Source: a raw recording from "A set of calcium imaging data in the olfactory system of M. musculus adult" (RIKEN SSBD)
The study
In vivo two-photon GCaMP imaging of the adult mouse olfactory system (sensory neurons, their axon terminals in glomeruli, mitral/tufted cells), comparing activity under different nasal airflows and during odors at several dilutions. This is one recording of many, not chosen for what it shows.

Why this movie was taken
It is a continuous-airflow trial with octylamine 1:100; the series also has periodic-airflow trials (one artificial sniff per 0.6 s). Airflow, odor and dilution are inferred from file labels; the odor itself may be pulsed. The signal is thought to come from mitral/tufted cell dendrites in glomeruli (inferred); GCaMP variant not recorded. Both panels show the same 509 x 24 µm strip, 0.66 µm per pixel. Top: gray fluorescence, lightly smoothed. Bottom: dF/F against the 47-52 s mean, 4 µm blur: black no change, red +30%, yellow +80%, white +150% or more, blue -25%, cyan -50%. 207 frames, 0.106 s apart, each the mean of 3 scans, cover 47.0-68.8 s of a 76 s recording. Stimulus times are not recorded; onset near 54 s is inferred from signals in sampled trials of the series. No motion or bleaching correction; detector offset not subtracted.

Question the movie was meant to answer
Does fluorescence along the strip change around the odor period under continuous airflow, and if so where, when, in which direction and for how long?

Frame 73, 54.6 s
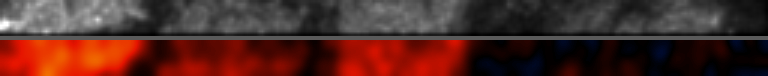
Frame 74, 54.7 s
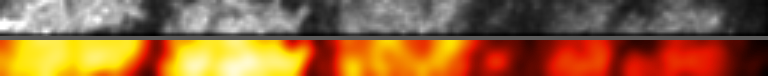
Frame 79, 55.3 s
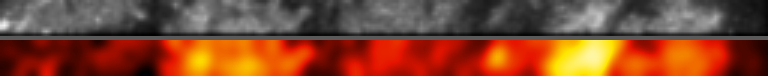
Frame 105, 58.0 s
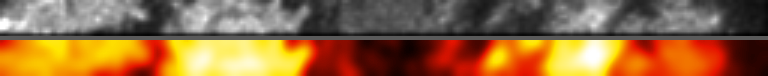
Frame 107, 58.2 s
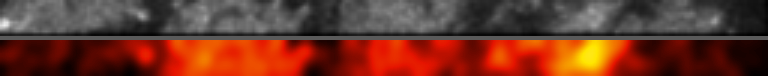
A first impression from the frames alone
The third glomerulus changes sign: excited by the first odor pulse, then lowered by each later one. Frames and notes: it rises with the others at onset to about 60% and turns down first. It then dips to about 8-20% at every neighbour peak and recovers to about 25-40% between, and falls with the others when the train ends. Inference: a steady odor-period excitation seems to have pulses of suppression subtracted from it. This could be lateral inhibition, reduced sensory input, or, since the notes say this glomerulus follows artificial sniffs, a small change in airflow when the odor valve opens. Established knowledge: short-axon and periglomerular cells can link glomeruli, and sensory neurons can respond to airflow pressure.

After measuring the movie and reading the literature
Odor pulses repeatedly dim one olfactory glomerulus
When octylamine was apparently pulsed into a steady nasal airflow, one glomerulus (a cluster of nerve endings in the mouse's smell centre) first brightened with its neighbours and then came to dim as they brightened: in all 8 measured cycles of one recording and clearly in the last 6 of 8 in a second, but in none of 16 cycles with rhythmic airflow.

The decisive controls for cause are missing: no blank pulses, flow trace, input imaging or receptor block. What follows is a firm observation in one glomerulus, probably in one animal, with an untested mechanism.

In Oca_29 the core of the third glomerulus (G3) is lower at its neighbours' peaks in 8 of 8 measured cycles, and so are the whole patch and each half of the core. Its correlation with G1 is -0.81, and its 0.6 s component is 0.166 during odor and 0.005 before. Only the middle inverts; edges and dark gaps follow the neighbours, as haze would, and subtracting haze strengthens the effect. Focus does not cycle (template r 0.68 at neighbour peaks and at troughs), lateral shifts are about 0.1 um, and G3 is not saturated. Averaging three scans blurs timing but cannot invert one patch alone.

The second continuous trial, Oca_30, repeats it less fully: 6 of 8 cycles clearly negative, none in the first two, with the phase drifting towards antiphase. Both periodic trials give 0 of 8, with G3 in phase.

So the first reader's sentence needs narrowing. 'Lowered by each later pulse' is true of Oca_29 only. In Oca_29 a notch and rebound already sit inside the first cycle (0.92, 0.45, 0.61). The change is a progressive shift from early excitation to antiphase dips. Nor is the excitation simply steady: it is gone within 0.3-0.4 s of the last rebound.

Why? In periodic flow the odor lowers G3's mean by 0.10-0.14, and odor end is followed by a rebound of 0.81-0.83, about twice the pre-odor maxima. G1, an equally strong airflow follower, stays below baseline then. That favours odor-linked suppression of G3 over a flow surge. Inhibition between glomeruli is the leading reading (about 45%), since the fall starts with or just after the neighbours' rise. Several results speak against it or are neutral: G1's airflow rhythm also shrinks under odor; dips deepen while G5 and G6 mostly decline; and Oca_30 lacks dips when neighbours respond most. These leave reduced or adapting sensory input (28%) and a valve-linked pressure change (20%) open.

The nearest paper opened, PMC6597857, reports inhalation-locked suppression in a few mitral and tufted cells; PMC11908152 reports suppressed glomeruli, and PMC7335155 sensory-neuron inhibition. What I did not find is a glomerulus turning antiphase over odor pulses in steady flow yet staying in phase with rhythmic flow. The likely source, Iwata et al. 2017, could not be read; the file label suggests it plots this recording (record). I score this a well-measured new case of a known kind.

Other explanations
1. Reduced or adapting sensory input in G3 (receptor inhibition by octylamine, presynaptic inhibition, or input adaptation), about 28%. For: odor lowers the airflow-driven signal and a rebound follows; dips grow through the train as the early excitation shrinks, as adaptation would give; inhibitory OSN responses are in print. Against: fast excitation of about 0.9 at odor onset in continuous flow. Not separable here.
2. Airflow or pressure change with each odor valve event, about 20%. For: G3 follows airflow strongly; no blank pulse; a brief flow drop could give dips. Against: G1 follows airflow equally (0.33-0.34) yet rises on each pulse, though odor drive could mask a drop; an identical mechanical event should dip from the first cycles of Oca_30, and it does not unless haze or the onset excitation hides it; the odor also lowers G3 in periodic flow.
3. Slow, phase-delayed excitation without inhibition, about 6%. For: lag is 0.33-0.39 s, not half a cycle, and in Oca_30 the phase drifts. Against: first response as early as G1's; notch and rebound in cycle 1 of Oca_29.
4. Motion, focus, haze, averaging, display, about 1%. Against: see artefact checks.

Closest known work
NEAREST OPENED: PMC6597857 (opened by passages): artificial inhalation, two-photon imaging; phasic inhalation-linked suppression in 8/93 mitral and 5/240 superficial tufted cell-odor pairs, sometimes with clean air. Same: suppression locked to each cycle. Left as new: a whole-glomerulus signal that moves from early excitation to antiphase dips over a pulse train in steady flow, and stays in phase with rhythmic flow.
PMC11908152 (opened by passages): suppressed and non-monotonic mitral/tufted glomeruli, modelled by intra- and interglomerular inhibition. Same: glomeruli suppressed while others are excited. Differs: concentration series, not pulse phase.
PMC7335155 (opened by passages): OSN antagonism and inhibitory responses. Same: a possible input-level source. Differs: sensory neurons, mixtures.
PMC4219419 (opened by passages): temporal diversity of mitral cells, tufted adaptation; no antiphase glomerulus in passages read.
PMC8127944 (opened by passages): most glomeruli follow plume fluctuations. Differs: external plumes, not pulses in a fixed nasal flow.
PMC12506969 (opened by passages): airflow sensing and bulb inhibition; behaviour and interneurons.
PMC6367436 and PMC4801895 (search abstracts only): selective lateral inhibition. Economo et al. 2016 and Liu et al. 2013 (cited): not opened.

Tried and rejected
Lateral motion: too small in continuous trials; registration failed with jumps near 100 um in periodic trials (repeatedly in Oca_31, once in Oca_32) and was not used there. Focus: no cycle-locked loss of fine structure. Haze: goes against the dip; subtraction strengthens it. 0.6 s rhythm before odor in continuous trials: absent in the core (0.004-0.005). Exact sign flip: rejected, lag 0.33-0.39 s of 0.60 s. 'Every later pulse': rejected for Oca_30. Upstroke detection in Oca_32 found 11 events and its output was cut off; replaced by the fixed-clock count in a check.
Could processing make it? Each frame is a mean of 3 scans, about 5.6 frames per cycle: this blurs peaks and timing but cannot invert one patch while others in the same frames rise. The excerpt (47.0-68.8 s of 76 s) contains the whole train. Averaging over rows hides any line-by-line difference. The dF/F panel was not used for measurement.

